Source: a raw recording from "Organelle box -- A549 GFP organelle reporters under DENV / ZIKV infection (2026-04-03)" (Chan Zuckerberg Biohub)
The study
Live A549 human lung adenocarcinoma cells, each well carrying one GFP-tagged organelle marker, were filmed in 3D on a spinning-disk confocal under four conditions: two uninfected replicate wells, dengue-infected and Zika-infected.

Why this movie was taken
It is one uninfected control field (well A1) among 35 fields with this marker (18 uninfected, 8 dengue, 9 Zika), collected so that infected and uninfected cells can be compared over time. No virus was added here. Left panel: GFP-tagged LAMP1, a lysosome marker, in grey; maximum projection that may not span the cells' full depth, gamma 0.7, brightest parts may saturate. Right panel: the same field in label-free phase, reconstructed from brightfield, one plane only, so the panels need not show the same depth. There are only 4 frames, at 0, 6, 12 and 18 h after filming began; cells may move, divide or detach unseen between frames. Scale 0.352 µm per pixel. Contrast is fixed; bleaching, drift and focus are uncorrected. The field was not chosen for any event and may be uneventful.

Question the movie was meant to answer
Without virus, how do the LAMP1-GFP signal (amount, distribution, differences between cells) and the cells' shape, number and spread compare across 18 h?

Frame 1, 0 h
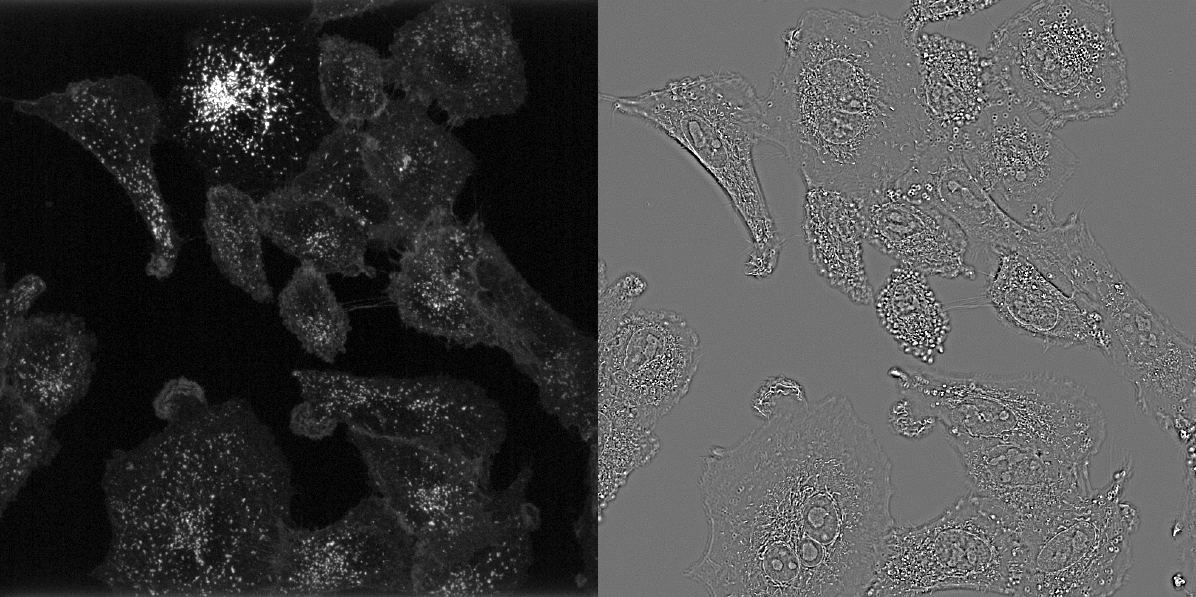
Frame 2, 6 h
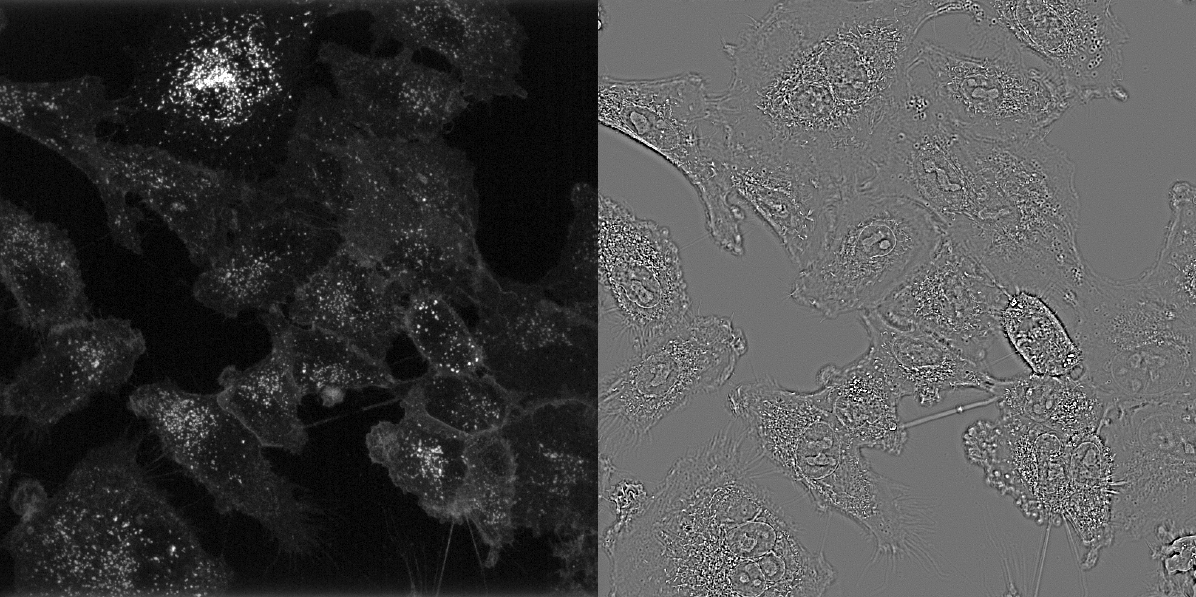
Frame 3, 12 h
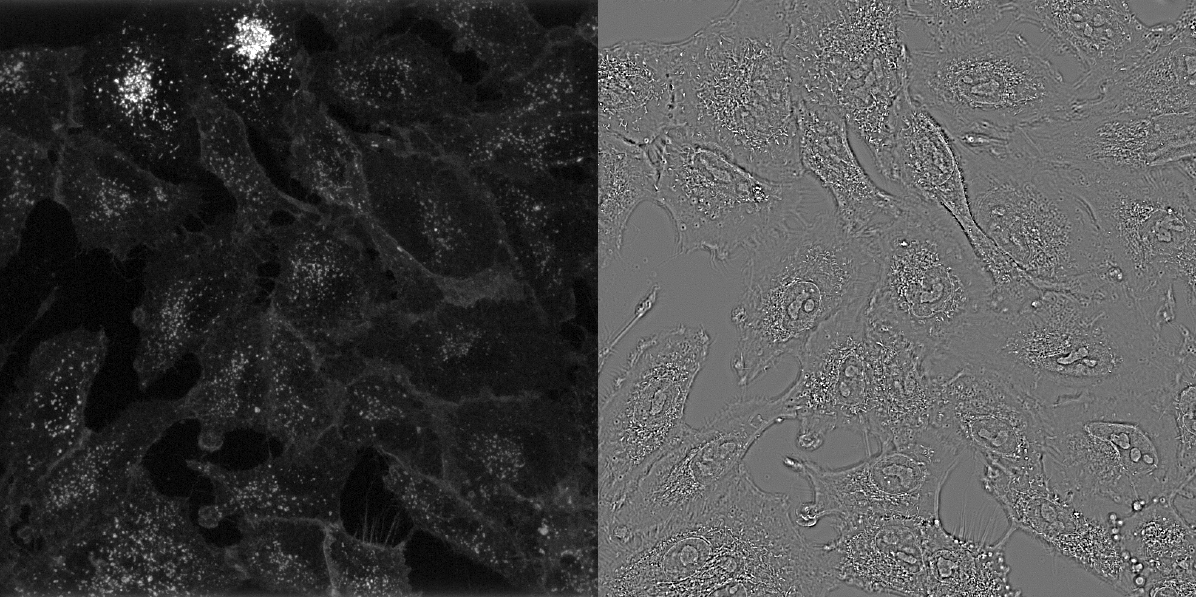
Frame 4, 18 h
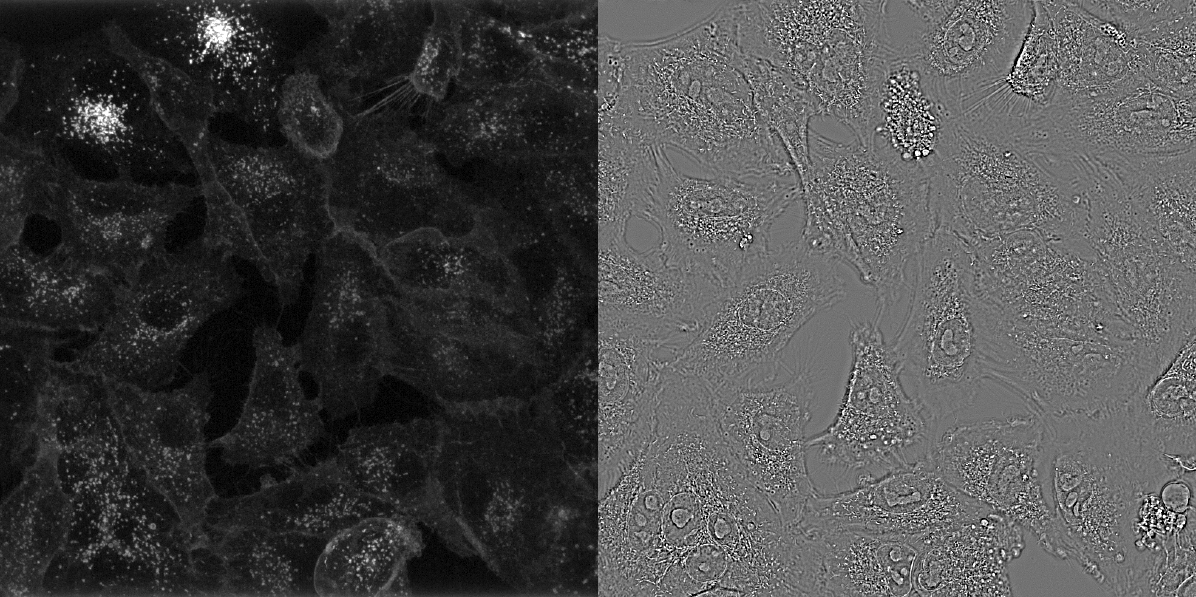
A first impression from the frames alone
A rare lysosome-bright, haze-poor LAMP1 state that appears to pass to two daughters. Frames: one cell far outshines all others in LAMP1 puncta, yet its diffuse or surface-like haze is weaker than its neighbours'. By 12 h two cells with the same paired traits stand there and persist to 18 h. Knowledge: simple overexpression of LAMP1 usually raises the surface pool as well, so bright lysosomes with low haze is not the obvious overexpression result. Inference: these cells may sort the reporter more completely to lysosomes, retrieve it faster from the surface, carry more lysosomes, or express a cleaved or differently inserted reporter, in a state stable through division. Division was not seen, and a second bright cell could have migrated in.

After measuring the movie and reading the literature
Rare lysosome-bright, haze-poor cells; division not shown
In 3 of 6 fields a few cells have far brighter lysosome signal than the rest but no more, and usually less, reporter elsewhere; in this movie the bright 'single cell' contains two nuclei at 0 and 6 h and two bright cells stand there by 12 h, with no division seen.

What the finding most needs is missing: no division is seen, there is no DNA label, and frames are 6 h apart. 'Passes to two daughters' is therefore untested.

LAMP1 sits mainly in lysosomes, with a smaller part cycling through the surface. Most cells of this A549 line show both puncta and a haze that outlines edges and retraction fibres. One cell near the top edge carries about 27% of the field's punctate signal at 0 and 6 h. Its haze by hand ROI is about 10-12, against 26-28 in an equally flat cell; at 12 h the gap is small (17-20 against 23-24).

I then ran a test without hand-placed ROIs, excluding spots. Regions over four times the median puncta occur in 3 of 6 movies, two uninfected wells and one Zika well. Haze lies below the frame median in 21 of 22 such region-frames, which are repeated views of about six cells. The effect is strong in uninfected2_4 (ranks 1-4 of 36-43) and only modest in this movie (ranks 1 to 16 of 29-42). One edge region goes firmly the other way. The same test removed my earlier claim that haze generally rises with puncta: the correlation falls from 0.53-0.75 to mostly near zero. So what stands is narrower: much brighter lysosomes without a matching rise in haze.

Phase corrects the 'single cell': it holds two nuclei at 0 and 6 h. Box sums stay flat from 6 to 12 h (1772 to 678+1081=1759), where an arriving cell should nearly double them; a fixed-radius sum rises (376 to 641) because it truncates the larger cell. Parting of what was already there is favoured, at about 75%, from one event. A dividing binucleate cell and two overlapped cells fit about equally; two bright cells in uninfected2_4 do merge and separate.

Could the data handling make this? Maximum projection can hide overlapped puncta and miss depth, saturation lowers bright sums, and gamma stretches dim haze. These make the budget approximate and could hide overlap. They do not readily create low haze beside normal-haze neighbours in the same frame. Excerpting to four frames is why lineage is unknown.

The cause is open: reporter variant or subclone is my preference (about 50%), with trafficking or lysosome content and autofluorescence behind. The record does not describe the construct. Nearest opened paper is PMC13193097, where surface LAMP1 shifts on perturbation in HeLa cells; spontaneous bright, haze-poor cells were not found in a short search. The practical point is that such cells can dominate field-level LAMP1 totals.

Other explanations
Cause of the bright/haze-poor state (with about 50% for a reporter/subclone variant):
1. True lysosome-content or trafficking state: about 25%. Fits the images; not testable here.
2. Lysosomal autofluorescence in cells without reporter: about 15%. For: low haze, weak reporters (experiment name). Against: unsaturated spots mostly have about 1.4-3 times ordinary amplitude. No second colour.
3. Flatness or thickness: about 7%. Against: an equally large flat cell with several nuclei in the same frame has haze 26-28; one control cell only.
4. Projection/display artefact: about 3% (see full report).

Origin of the two cells:
5. Binucleate cell dividing: about 40%. For: one shared outline at 0 h. No mitotic figure; nuclear areas at 12/18 h not measurable.
6. Two overlapping cells parting: about 35-40%. For: unequal nuclei; in uninfected2_4 two bright cells merge and separate. Against: no internal border seen.
7. A second cell migrated in: about 20-25%. Against: box total flat rather than nearly doubled. As a noise guide, the two persisting bright cells in uninfected2_4 sum to 570, 617, 527, 391, so swings of up to about 25% per step occur without any arrival. For: the fixed-radius sum rises, though truncated.

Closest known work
Nearest opened: PMC13193097 (passages). Newly made LAMP1 travels largely via the plasma membrane to lysosomes; Arl8b loss raises surface LAMP1. Same: the surface/lysosome balance can shift. Differs: HeLa, perturbed, opposite direction. Left as new: only that a few unperturbed A549 reporter cells look lysosome-bright with little haze.

PMC13102219 (opened, passages): ectopic Rab11 with LAMP1-GFP creates an artefactual shared compartment. Same: reporter expression alters apparent localisation. Differs: transient expression, no such subclone.

PMC8836802 (opened, passages): LAMP1 lysosomes shared symmetrically or asymmetrically in human neural stem cell divisions. Differs: cell type, divisions actually seen.

PMC2679017 (abstract only): heterogeneous GFP expression in transgenic tobacco lines reduced by cloning. PMC5355243 (abstract only): binucleated intermediates divide in human bronchial epithelial and mesothelial cells.

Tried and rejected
Positive haze-puncta correlation as a general rule: rejected after spots were excluded. Flat-cell explanation: disfavoured by one control cell. Division from phase: not obtained. Spot footprint: 6-10 px in bright cells against 9-12 px in ordinary ones; biased by crowding and threshold, not used. Hand ROIs that went against the reading: uninfected2_4 0 h 'bright' 19.3 against neighbours 4.1 and 26.3; ZIKV_4 6 h 'bright' 37.9 against 29.3 and 70.9; main 0 h control 2.2. These look misplaced or contaminated; the automated test without hand placement gives 6.8-8.3 and 11.3 at those bright cells, below frame medians of 27.8 and 20.0. One edge region in ZIKV_4 at 18 h stays contrary (38.2, highest of 41).

